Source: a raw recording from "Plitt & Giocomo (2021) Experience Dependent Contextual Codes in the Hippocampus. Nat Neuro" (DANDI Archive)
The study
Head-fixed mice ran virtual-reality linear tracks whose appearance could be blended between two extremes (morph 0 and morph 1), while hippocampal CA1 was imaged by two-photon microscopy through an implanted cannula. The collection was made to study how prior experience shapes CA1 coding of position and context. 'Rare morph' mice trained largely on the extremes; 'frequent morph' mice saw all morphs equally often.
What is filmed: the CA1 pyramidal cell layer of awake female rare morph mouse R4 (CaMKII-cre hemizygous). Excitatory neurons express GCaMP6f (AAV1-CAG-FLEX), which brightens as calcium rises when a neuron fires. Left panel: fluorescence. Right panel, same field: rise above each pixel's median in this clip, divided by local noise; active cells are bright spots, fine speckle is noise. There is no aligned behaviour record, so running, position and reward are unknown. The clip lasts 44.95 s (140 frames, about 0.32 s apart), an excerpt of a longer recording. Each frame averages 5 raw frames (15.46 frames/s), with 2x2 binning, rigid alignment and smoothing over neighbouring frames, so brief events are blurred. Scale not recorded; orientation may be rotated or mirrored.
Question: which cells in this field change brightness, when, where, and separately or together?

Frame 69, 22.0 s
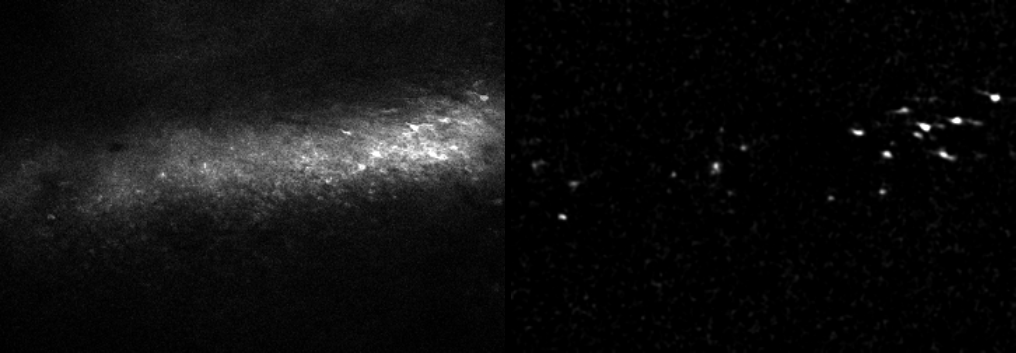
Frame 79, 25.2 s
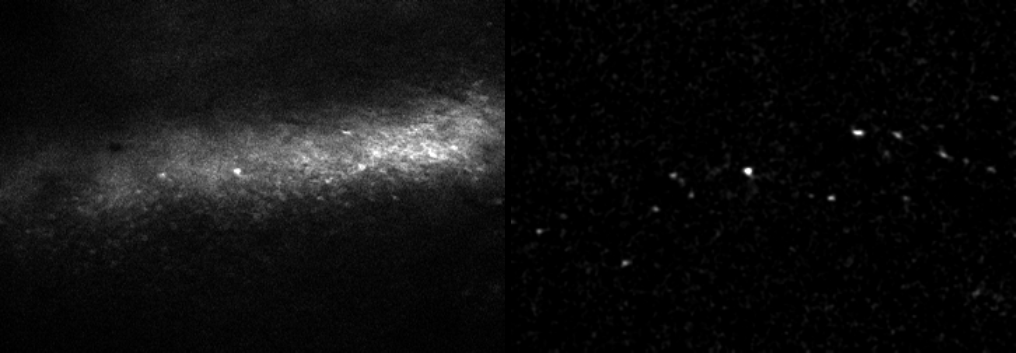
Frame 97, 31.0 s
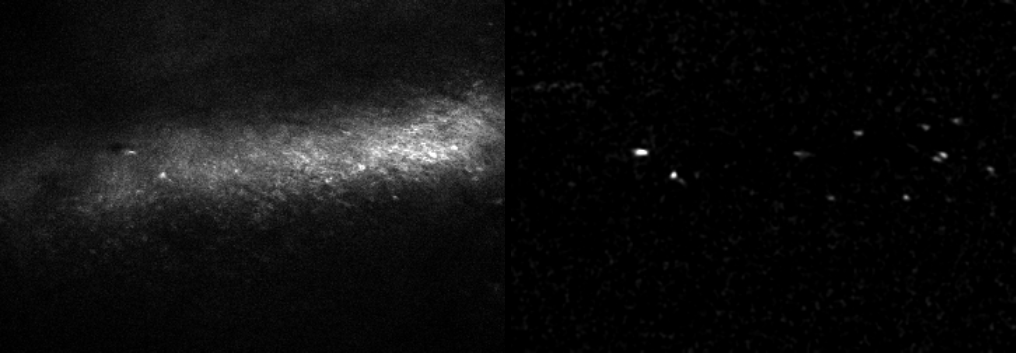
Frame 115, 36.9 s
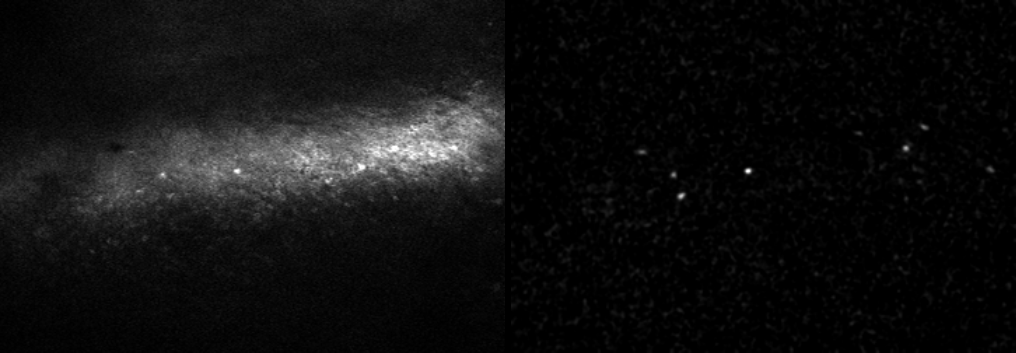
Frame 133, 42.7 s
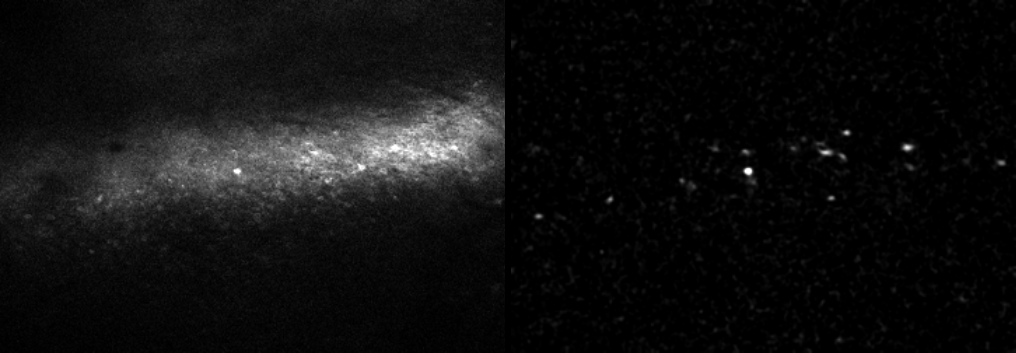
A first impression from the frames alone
A pair of pyramidal cells fires together four times but is not locked. The frames show both lit at 21.7 to 23.6, 32.0, 35.9 and 44.6 to 45.0 s, yet one fires largely alone at 25 to 29 s and the other at 40.7 to 41.7 s. The notes give r about 0.7, above the tested time shifts. Other cells lie between them and follow different courses, so movement alone explains it poorly. Similar place or context tuning, or partly shared input, is inferred. The pair was chosen after seeing the clip.

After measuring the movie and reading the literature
Two brain cells often switch on together, loosely
Two mouse memory-area cells repeatedly brighten at the same moments in the second half of this clip, more than most repeatedly active pairs there, but each sometimes brightens alone, the evidence depends on how cells are chosen, and the cause cannot be tested without the mouse's behaviour.

What cannot be tested comes first: the cause. There is no behaviour record, and the rest of the recording, which alone would be free of the choice made after viewing, is not available.

The events are real. Cell A (132, 347) and cell B (127, 415) both rise strongly at all four named times, about 22, 32.3, 35.9 and 44.6-45 s. Of A's seven detected events, four have a B event within one frame and five within two. A peaks without B at 39.5 s, B without A at 15.5 and 40.8 s. The statement that one fires largely alone at 25-29 s needs correcting: B has smaller transients there too. What varies is response size as well as timing.

How strong is the pairing? Over the clip r is 0.77, but that mostly reflects both cells becoming active at 21 s; from then it is 0.55. On signal level, selection removes significance: family-wise p is 0.21 among 15 pairs and 0.99 among 91. Using rises only, which removes slow decay, the pair is first of 15 with p = 0.009, and first in wider sets, where p runs from 0.016 to 0.53 with the threshold and start time. I ran that test second, so I call the excess modest. A comparably strong pair occurs in two of five other movies, so such pairs are not rare. The order of onset flips, giving no sign that one cell leads.

Could processing have made it? Averaging five frames and smoothing over neighbours blurs onsets by over half a second and hides any finer order, but it acts equally on shifted controls. Traces come from the fluorescence panel, not the median-subtracted one; B clips at white in 41 frames, flattening peaks. Motion is at most 0.1 px and removing background leaves the correlation. Excerpting matters most: only 24 s hold the effect.

The wider pattern is that 75 regions fire about once before 21 s and 37 about twice afterwards, with recurrence rising from 0.33 to 0.50. The cut was chosen after viewing, and slow running in four of four movies with behaviour did not reproduce it.

In the other clip of the same field A is near-silent and B fires once: not repeated, not refuted.

The source paper could not be opened. The nearest paper opened, PMC10842170, already describes second-scale cofiring of some CA1 pairs and not others. Only this single example is new. Shared tuning or input stays an inference.

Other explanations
1) Chance overlap of two bursty cells in one active epoch, picked after viewing (about 0.2). For: level tests and wide-set tests above. Against: rise correlation exceeds all shifts and is first in every set. 2) Shared place, context or event tuning (about 0.1 as the specific cause). For: repeated co-onset. Against: irregular spacing with some events 3-4 s apart, against about 8 s laps in this mouse's other clip, where they do not co-fire over two full laps and part of a third. Untestable here. 3) Pair-specific synaptic or shared input (about 0.04). For: excess co-onset. Against: inconsistent order, separate amplitudes. 4) Stopping or arousal recruiting a small set: overlaps the best explanation. Against: slow-running bins did not show more onsets per active ROI than fast ones in 4 of 4 movies with behaviour (0.64 v 1.61, 0.69 v 1.55, 1.22 v 1.38, 0.89 v 0.89), though slow bins are only 7-49 frames. 5) Motion, neuropil or crosstalk (below 0.03): residual shifts at most 0.1 px, intervening ROIs differ, both cells have solo events.

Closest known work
Nearest: PMC10842170 (passages opened): mouse CA1 calcium imaging, cell-pair coactivity in 1-s bins; states that some place-cell pairs with overlapping fields reliably cofire while others do not. Same: second-scale cofiring of separated CA1 cells. Differs: populations, known position, several weeks. Left as new: only this one pair, without behaviour. PMC12933062 (passages opened): place fields no more similar for neighbours than for distant pairs, so a similar pair at a distance is ordinary; open arenas. PMC13400744 (passages opened): a subset of CA1 place cells raises firing at state transitions during immobility; a lead for the change at 21 s, with behaviour known and electrophysiology. PMC7616439 (passages opened): CA1 pairwise coactivity graphs at theta timescale.

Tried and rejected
Whole-clip shifts as the null: too lenient, because the cells switch on at 21 s. Ranking over all ROIs by level: dominated by single-event pairs, so repeated among repeat-firing cells. My first verdict, 'unremarkable after selection', rested on level correlation; the rise-only test went against it and it is softened. Leader-follower order: rejected. Fixed rhythm: autocorrelation peaks at 3.6 s (A) and 3.9 and 9.1 s (B), too few cycles. Slowing in other movies: not seen. Event amplitudes printed in a check used windows that reach into neighbouring events, so they were not used for solo events.

